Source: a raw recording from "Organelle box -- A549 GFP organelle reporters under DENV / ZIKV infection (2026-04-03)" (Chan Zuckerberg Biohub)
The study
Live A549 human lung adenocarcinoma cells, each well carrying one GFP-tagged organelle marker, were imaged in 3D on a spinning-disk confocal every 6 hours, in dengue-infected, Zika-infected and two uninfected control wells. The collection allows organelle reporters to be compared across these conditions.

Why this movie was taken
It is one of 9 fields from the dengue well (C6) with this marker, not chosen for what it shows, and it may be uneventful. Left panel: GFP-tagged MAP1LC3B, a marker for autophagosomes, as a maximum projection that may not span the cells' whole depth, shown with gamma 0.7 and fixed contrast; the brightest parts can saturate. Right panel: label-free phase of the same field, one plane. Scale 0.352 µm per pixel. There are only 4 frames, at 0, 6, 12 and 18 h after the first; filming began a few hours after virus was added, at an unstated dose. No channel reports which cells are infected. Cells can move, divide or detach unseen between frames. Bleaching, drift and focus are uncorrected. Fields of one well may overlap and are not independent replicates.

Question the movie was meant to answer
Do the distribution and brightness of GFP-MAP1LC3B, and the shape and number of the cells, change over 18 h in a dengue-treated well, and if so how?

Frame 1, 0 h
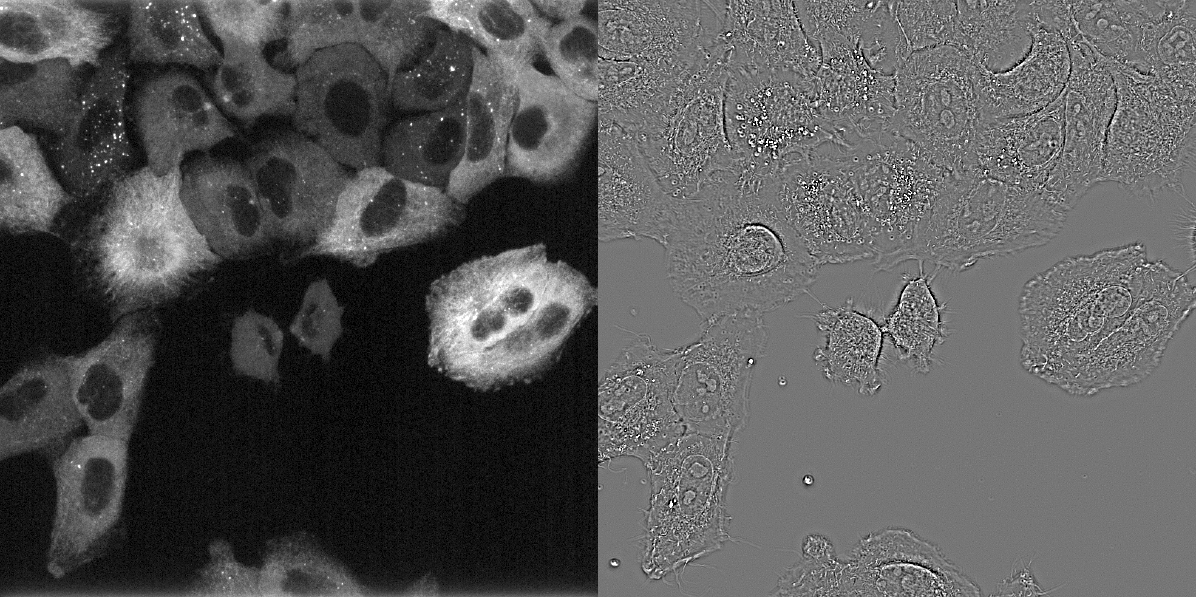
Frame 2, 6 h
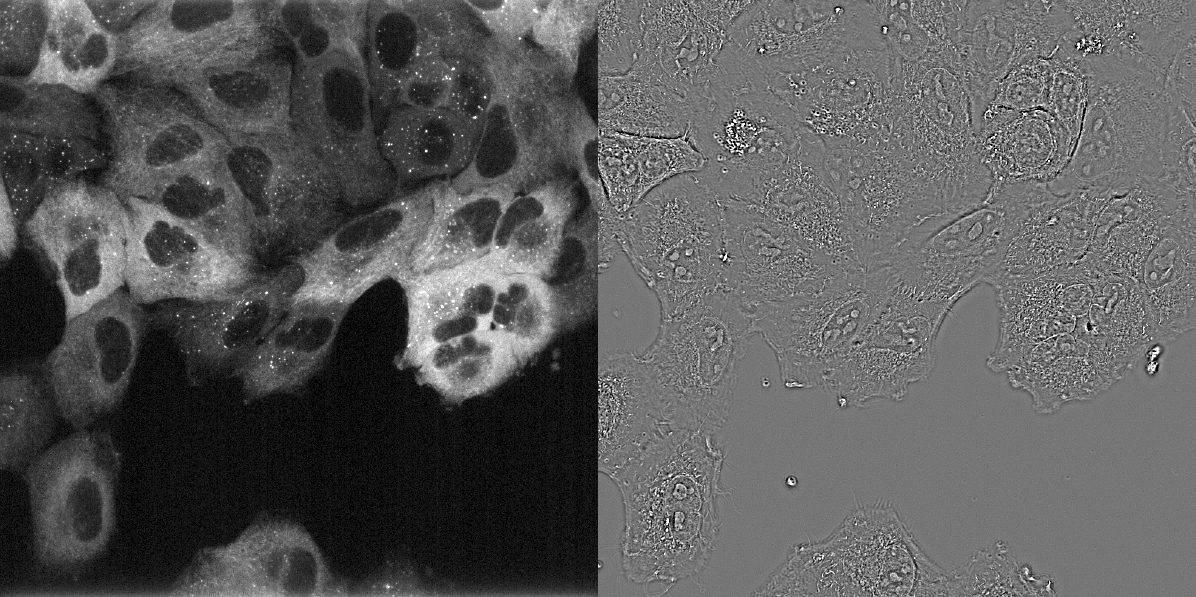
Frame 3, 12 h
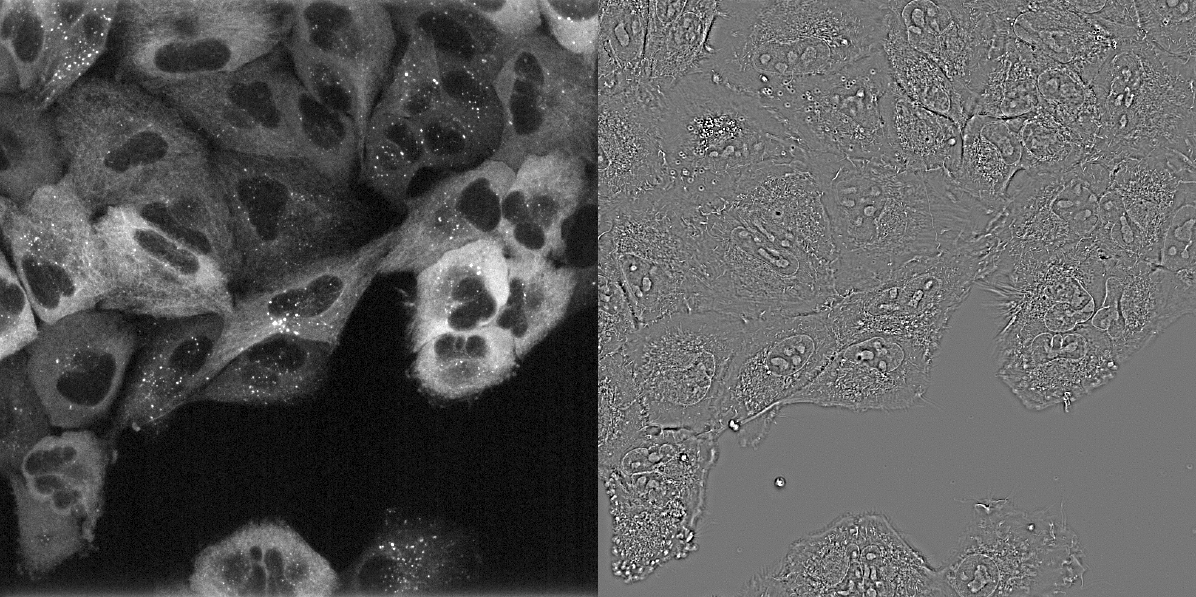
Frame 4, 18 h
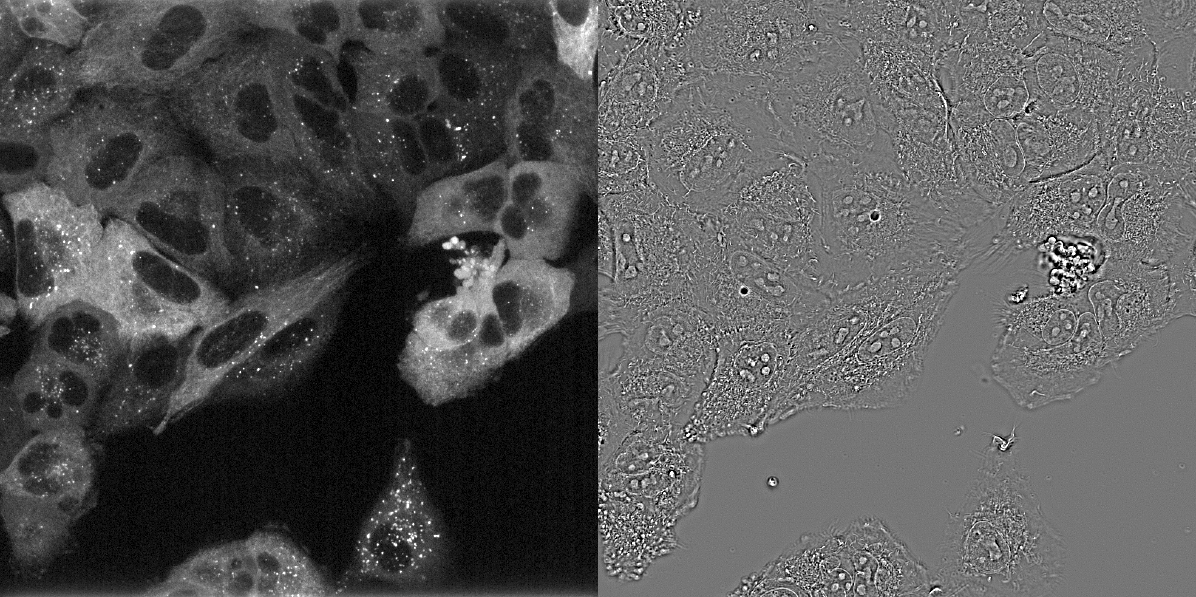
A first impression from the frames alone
A dim, isolated cell puts an unusually large share of its LC3 reporter into puncta. Frames: this cell is already punctate and faint at 12 h; at 18 h it has the densest puncta in the field over weak diffuse signal, concentrated round the nucleus, while brighter cells have few puncta. Inference: its diffuse pool may have been drawn onto membranes or degraded, so the ratio of punctate to diffuse reporter may mark a distinct state (stress, blocked flux, infection, or the lack of neighbours) that total brightness misses. Alternatively the cell simply expresses little reporter, which makes puncta stand out. Similar cells were noted in an uninfected well, so infection is not required.

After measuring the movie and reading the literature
Rare puncta-rich LC3 cell, also without virus
One cell in a dengue-treated well carries an unusually large share of its autophagy marker in bright dots, but a few cells in an uninfected well carry as much or more, so virus is not needed to produce this look; its cause is untested.

What cannot be tested comes first: no channel reports infection, flux, reporter expression or autofluorescence, and the cell is followed for two usable frames. Its cause is therefore untested.

The LC3 reporter in a living cell is split between a diffuse pool and bright dots, usually read as autophagosomes. The first reader noticed one cell, at the edge of an open area in the dengue well, with many dots over weak diffuse signal. The dots are there. The cell is flat and punctate at 12 h and tapered with a dense perinuclear cloud at 18 h.

At 18 h it is a real outlier. With a fixed spot threshold, 11 of 1507 regions have an equal or larger share in dots, none in its own movie. Among regions of similar diffuse brightness, 1 of 403 reaches it (2 of 403 with a noise-adaptive threshold). Its absolute spot signal is reached by 6 of 1507 (25 adaptively). Regions are parts of cells repeated over time, not independent cells. At 12 h it is much less unusual: 11 to 18 of 149 matched regions reach it.

'Dim' is true at 12 h but not at 18 h (36th percentile), and the diffuse signal doubled between the two frames. The idea that its diffuse pool was drained is not supported.

Virus is not needed for this look. At that fixed threshold all 11 regions are in one uninfected movie, where hand-placed discs find three such cells at 12 h and three at 18 h in one cluster; this survives moving the disc. It does not survive every threshold: other fixed thresholds add one Zika region, and the adaptive measure gives 62 regions, 19 of them in dengue or Zika movies. Infection of this one cell is not excluded. Isolation explains little: crowding has no relation to share at given diffuse level, though a cruder measure showed a weak one.

The proposed refuting test gave a mixed answer. Share falls strongly with diffuse brightness by the adaptive threshold, in controls too (rho -0.63), but not by fixed thresholds.

A maximum projection sums up dots from every plane but not the diffuse pool, so it can inflate the share and change it with cell thickness. It cannot create the dots. Clipping makes them look weaker.

I prefer ordinary variation between A549 cells (about 60%, inference); whether it is inherited is only suggested by adjacency. The nearest opened paper finds more LC3 compartments in migrating cells; what is left as new is a small count. The record reports none of it.

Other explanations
Probabilities overlap.
1. Low reporter expression makes puncta stand out: about 15% as sole cause. For: adaptive share falls with diffuse signal (rho -0.64; -0.63 uninfected); the upper tail is widest among the dimmest fifth (95th percentile 0.099 versus 0.036-0.054). Against: with fixed thresholds the share does not fall (rho 0.03 and 0.07); at 18 h absolute spot signal is very high and diffuse signal is near middling. Viable at 12 h.
2. Diffuse pool drawn onto membranes or degraded: about 10%. Test (fall of diffuse as puncta rise) came out against it in this cell: diffuse 53 to 110, though shape and position changed.
3. Dengue infection: about 15%, not testable. Not necessary, since uninfected cells do the same; not excluded for this cell.
4. Lack of neighbours: about 5-10%. Against: partial rho of share with crowding 0.02, uninfected -0.05. For: an earlier, cruder measure gave a weak raw rho of -0.10 (p=0.0001), and high-share regions have slightly lower crowding (0.88 versus 0.94).
5. Autofluorescent lysosomes or lipofuscin: about 10%, no GFP-free control.
6. Blocked or raised flux: cannot be told apart here.
7. Projection and display: a maximum projection stacks puncta from all planes but takes only the brightest plane of the diffuse pool, so it can inflate the share and vary with cell thickness; clipping can lower it. It cannot create the dots, and applies to all cells, but could contribute to rank and to the 12-18 h change. About 10% as main cause; noise or edge glow under 3%.

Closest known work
Nearest opened: PMC8534269 (passages). RFP-GFP-LC3 live imaging on micropatterns; directed migration raises the number and area of autophagosomes and polarises them at the front of the nucleus. Same: LC3 dots vary between cells with motility. Differs: HEK-HT cells, tandem reporter, controlled shape; no punctate/diffuse share against brightness in the passages read.
PMC9965018 (opened, passages): doubts that overexpressed GFP-LC3 reports autophagy accurately and builds an endogenous EGFP-LC3B line. Differs: 293T drug screen.
PMC10670127 (opened, passages): A549 with mCherry-EGFP-LC3B; heterogeneity profiles are of a sphingolipid probe under drugs.
PMC11754400 (abstract only): tumour subpopulations with differing autophagic flux in a mouse SCLC model.
PMC6625982 (abstract only): LC3-positive structures in autophagy-deficient cells.
PMC7996087 (guidelines) was not available.
Left as new: only the count of such cells in these A549 wells, a small descriptive addition.

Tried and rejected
First measure with a 17-px median background: texture dominated, and puncta inflated the diffuse level; by it 9 of 1528 regions ranked above the focal cell, 8 in uninfected2_0 and 1 in ZIKV_0. Adaptive threshold penalises bright textured cells; fixed thresholds pick up texture in the brightest. Neither supports a law of share against expression. The 'only uninfected' wording of my first draft holds at threshold 80 alone and is withdrawn as a general claim. A check stopped on a coding error and was rerun in a check. DENV_3, DENV_7, ZIKV_5 and uninfected2_6 were not opened (the limit of 5 movies was used). No well-level comparison is made.

